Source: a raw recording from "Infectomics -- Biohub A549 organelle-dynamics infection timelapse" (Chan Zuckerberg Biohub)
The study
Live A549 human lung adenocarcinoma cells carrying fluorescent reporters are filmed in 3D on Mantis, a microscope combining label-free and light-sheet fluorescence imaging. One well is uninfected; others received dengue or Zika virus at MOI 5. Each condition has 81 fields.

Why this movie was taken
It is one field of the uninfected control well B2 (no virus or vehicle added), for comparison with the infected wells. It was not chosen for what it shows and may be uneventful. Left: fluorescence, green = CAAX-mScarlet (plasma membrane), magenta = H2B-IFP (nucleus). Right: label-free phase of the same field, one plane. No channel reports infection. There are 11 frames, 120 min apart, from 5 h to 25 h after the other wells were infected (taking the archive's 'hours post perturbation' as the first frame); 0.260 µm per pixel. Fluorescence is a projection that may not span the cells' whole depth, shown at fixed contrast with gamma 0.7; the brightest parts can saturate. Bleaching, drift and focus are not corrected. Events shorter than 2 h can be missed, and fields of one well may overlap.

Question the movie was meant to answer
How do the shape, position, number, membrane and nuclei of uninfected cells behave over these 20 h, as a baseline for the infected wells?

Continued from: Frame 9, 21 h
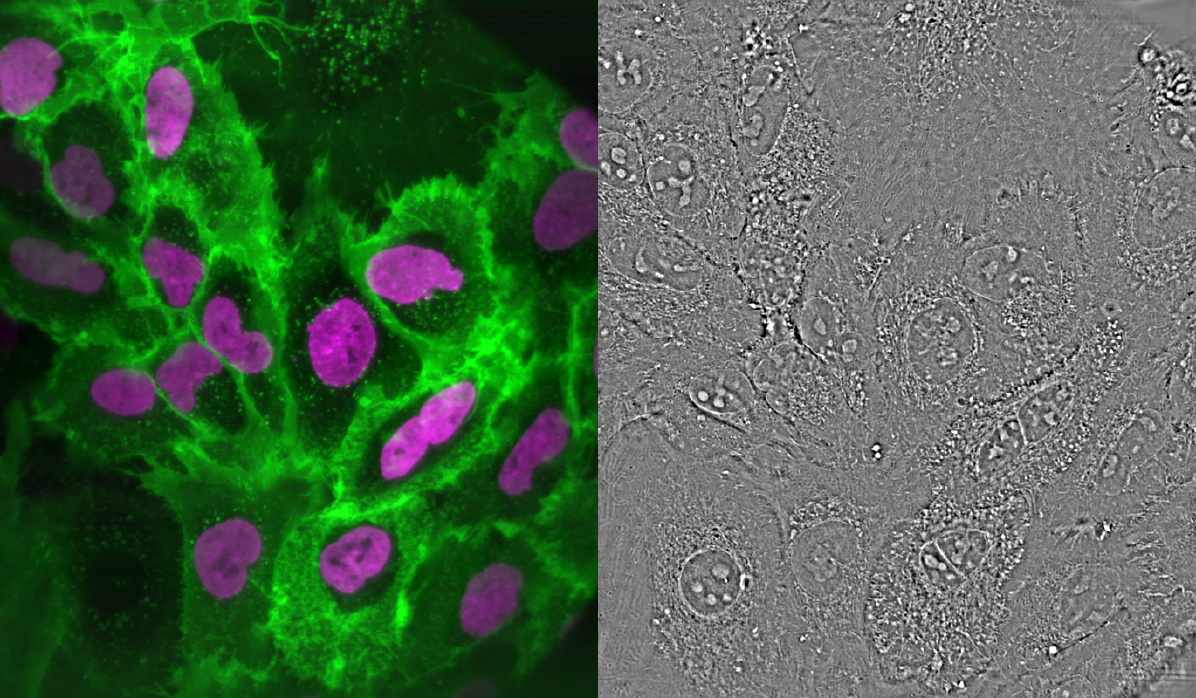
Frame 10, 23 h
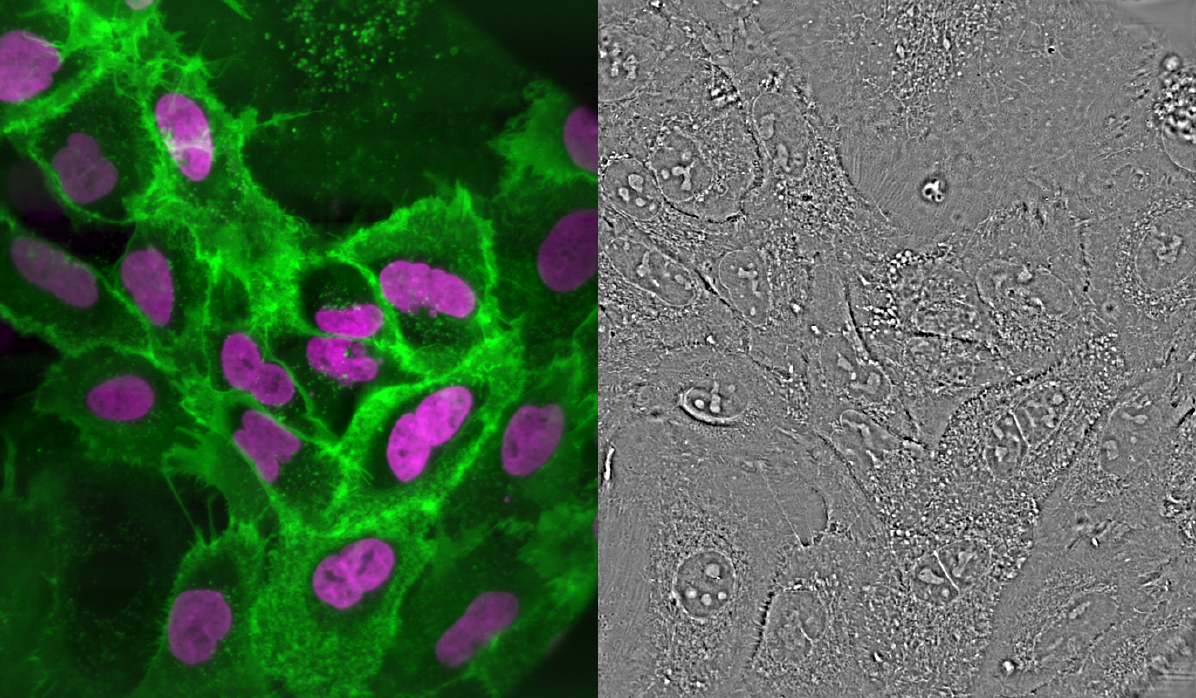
The cell with the blebbed nucleus has very probably divided. Its single large nucleus, coarsely textured at 21 h as if in prophase, is replaced by two smaller, flattened H2B-bright nuclei lying parallel, with a thin CAAX-positive membrane between them. CAAX puncta cluster mainly on each nucleus's outer side, probably recycling endosomes or Golgi near the old spindle poles. The upper nucleus is compact, but the lower is lobed around a notch that holds a small round H2B body, suggesting uneven envelope reassembly or lagging chromosomes. The mother carried chromatin fragments beside her nucleus throughout, so old micronuclei entering this mitosis are another possible source.

The two daughters of the formerly mottled nucleus remain as separate interphase cells on either side of the two-lobed one, supporting that division.

The upper granular cell's two nuclei still touch without a membrane partition, supporting failed cytokinesis. In the cell above the new daughters, the nucleus has lost its prominent bleb but gained shallow lobes, with small buds along one side.

The spread cell near the lower left has crawled downward by about 19 µm, trailing long retraction fibres across a newly opened gap.

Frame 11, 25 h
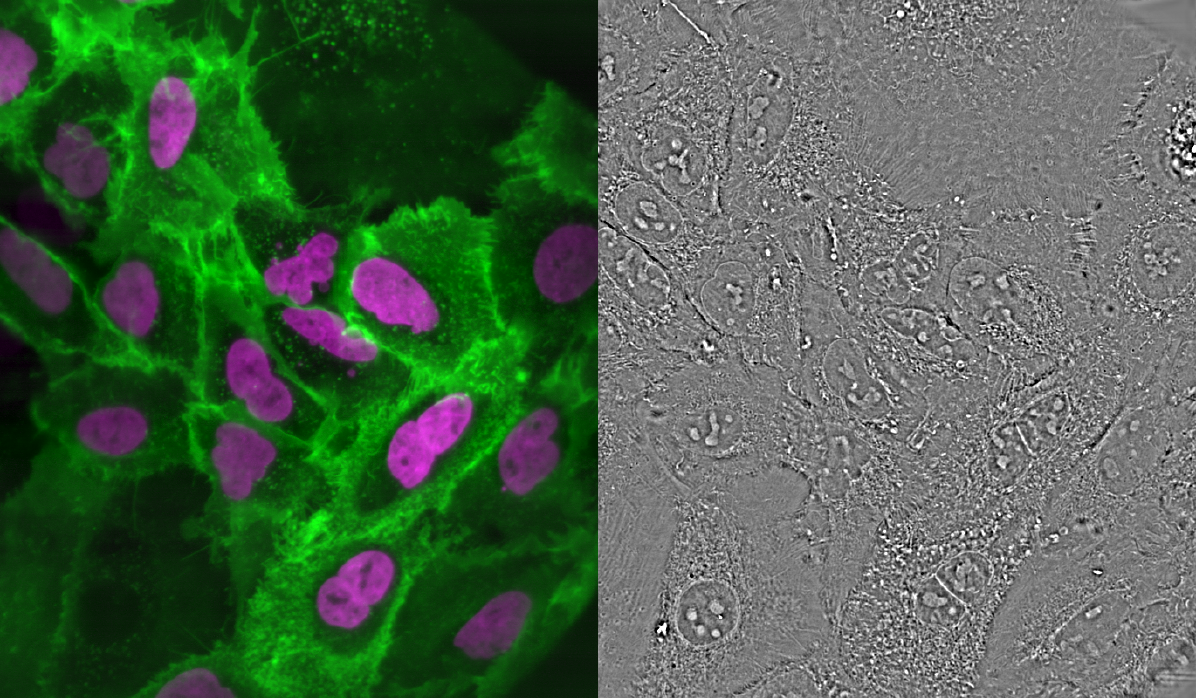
The central division is now confirmed: its two daughters have entered G1 as separate cells, their nuclei larger and less parallel, with nucleolar holes and a CAAX-positive border between them. Chromatin segregation or envelope reassembly was probably faulty. The upper nucleus, compact at 23 h, is now deeply lobed with several small H2B bodies around it, while the lower one is elongated with a small body lying apart. These are probably micronuclei, from lagging chromosomes or from the fragments the blebbed mother nucleus already carried, though some may be buds still attached. Her nuclear defect has therefore reappeared, and worsened, in her daughters.

The neighbouring scalloped nucleus, which belongs to the separate cell above, has smoothed to an oval with a small ragged end, so its outline is changeable. The two-lobed nucleus and both granular cells' paired nuclei persist, supporting stable binucleation.

Migration continues: the lower-left cell has moved almost out of view, and a comb of membrane strands, probably retraction fibres, now links cells in the upper left. As a baseline, micronuclei, lobed nuclei and binucleation all appear without virus.

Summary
This uninfected A549 layer is a loosely joined, migratory epithelium that keeps dividing. CAAX-mScarlet shows spiky contacts, trailing tails and probable retraction fibres forming and disappearing between frames as cells exchange neighbours, some probably moving 20 µm or more in 2 h. Cells round up, segregate chromatin and respread within about 2 h, so most mitoses fall between frames. The clearest sequence is at the lower left: rounded with condensed chromatin at 7 h, two interphase daughters at 9 h. Five other divisions very probably occurred: the lower granular cell by 7 h, the upper granular cell by 13 h, a lower-right cell by 19 h, the cell beside the two-lobed nucleus by 21 h (chromatin condensing at 19 h) and the blebbed-nucleus cell in the centre by 23 h (condensing at 21 h).

Not all succeeded. The upper granular daughters were tied by a clear chromatin bridge from 15 to 19 h, lost the membrane between them by 19 h and were binucleate by 21 h. The lower granular daughters were apart at 7 and 9 h and shared one membrane-free zone from 11 h. The blebbed nucleus carried fragments from 5 h, and its division left a lobed nucleus and small H2B bodies. The two-lobed nucleus persisted from 11 h.

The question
Partly answered. Shape and position change continually (compare 5, 15 and 25 h), and membrane stays concentrated at contacts. I count roughly 21 H2B-positive nuclei at 5 h and 20, in 18 cells, at 25 h, edges included, so departures probably offset divisions; this is not a growth rate. Most nuclei stay smooth and interphase, but blebs, lobes, small chromatin bodies, a chromatin bridge and paired nuclei occur without virus (5, 15, 21, 25 h). Two other fields of this well also contain lobed nuclei or small bodies, and one shows similar chromatin threads. I saw no cell in the act of dying, but probable remnants of dead cells are present: a refractile ball with small H2B fragments at 7 and 9 h, and a vesicle-filled body with H2B specks at 17 h. Later dimming of CAAX and H2B may be bleaching. These fields, with 2 h gaps, cannot give baseline frequencies.

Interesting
1. Two adjacent granular cells divided (by 7 and 13 h), then each became binucleate within about 4 to 6 h. In the upper cell a chromatin bridge preceded loss of the partition, as when unresolved bridges make the furrow regress in other human cells [PMC8699595]; in the lower cell no bridge was seen. A shared, perhaps inherited, defect is possible. I am fairly confident of both binucleations, less of a shared cause. 3D membrane stacks, 5–10 min imaging and midbody or LAP2β markers would test it.

2. The blebbed nucleus with fragments divided, and both daughters had small H2B bodies (23–25 h), so an existing nuclear defect probably passed through mitosis. The bodies are probably micronuclei. Ruptured micronuclei can recruit cGAS [PMC9894866], though one study found this rarely activates STING [PMC10837050], so any effect on innate-immune readouts in infected wells is uncertain. I am fairly confident of the bodies, unsure they are detached. Lamin, centromere and cGAS staining would test this.

3. A large, flat, reporter-poor cell at the lower left kept one round nucleus for 20 h. The dim area at the top has weak CAAX above that of true gaps, textured phase and, by 21 h, CAAX puncta, so it is probably another such cell rather than a free edge. Silenced reporter, senescence or polyploidy are guesses. DNA dye, senescence-associated β-galactosidase and EdU would distinguish them.

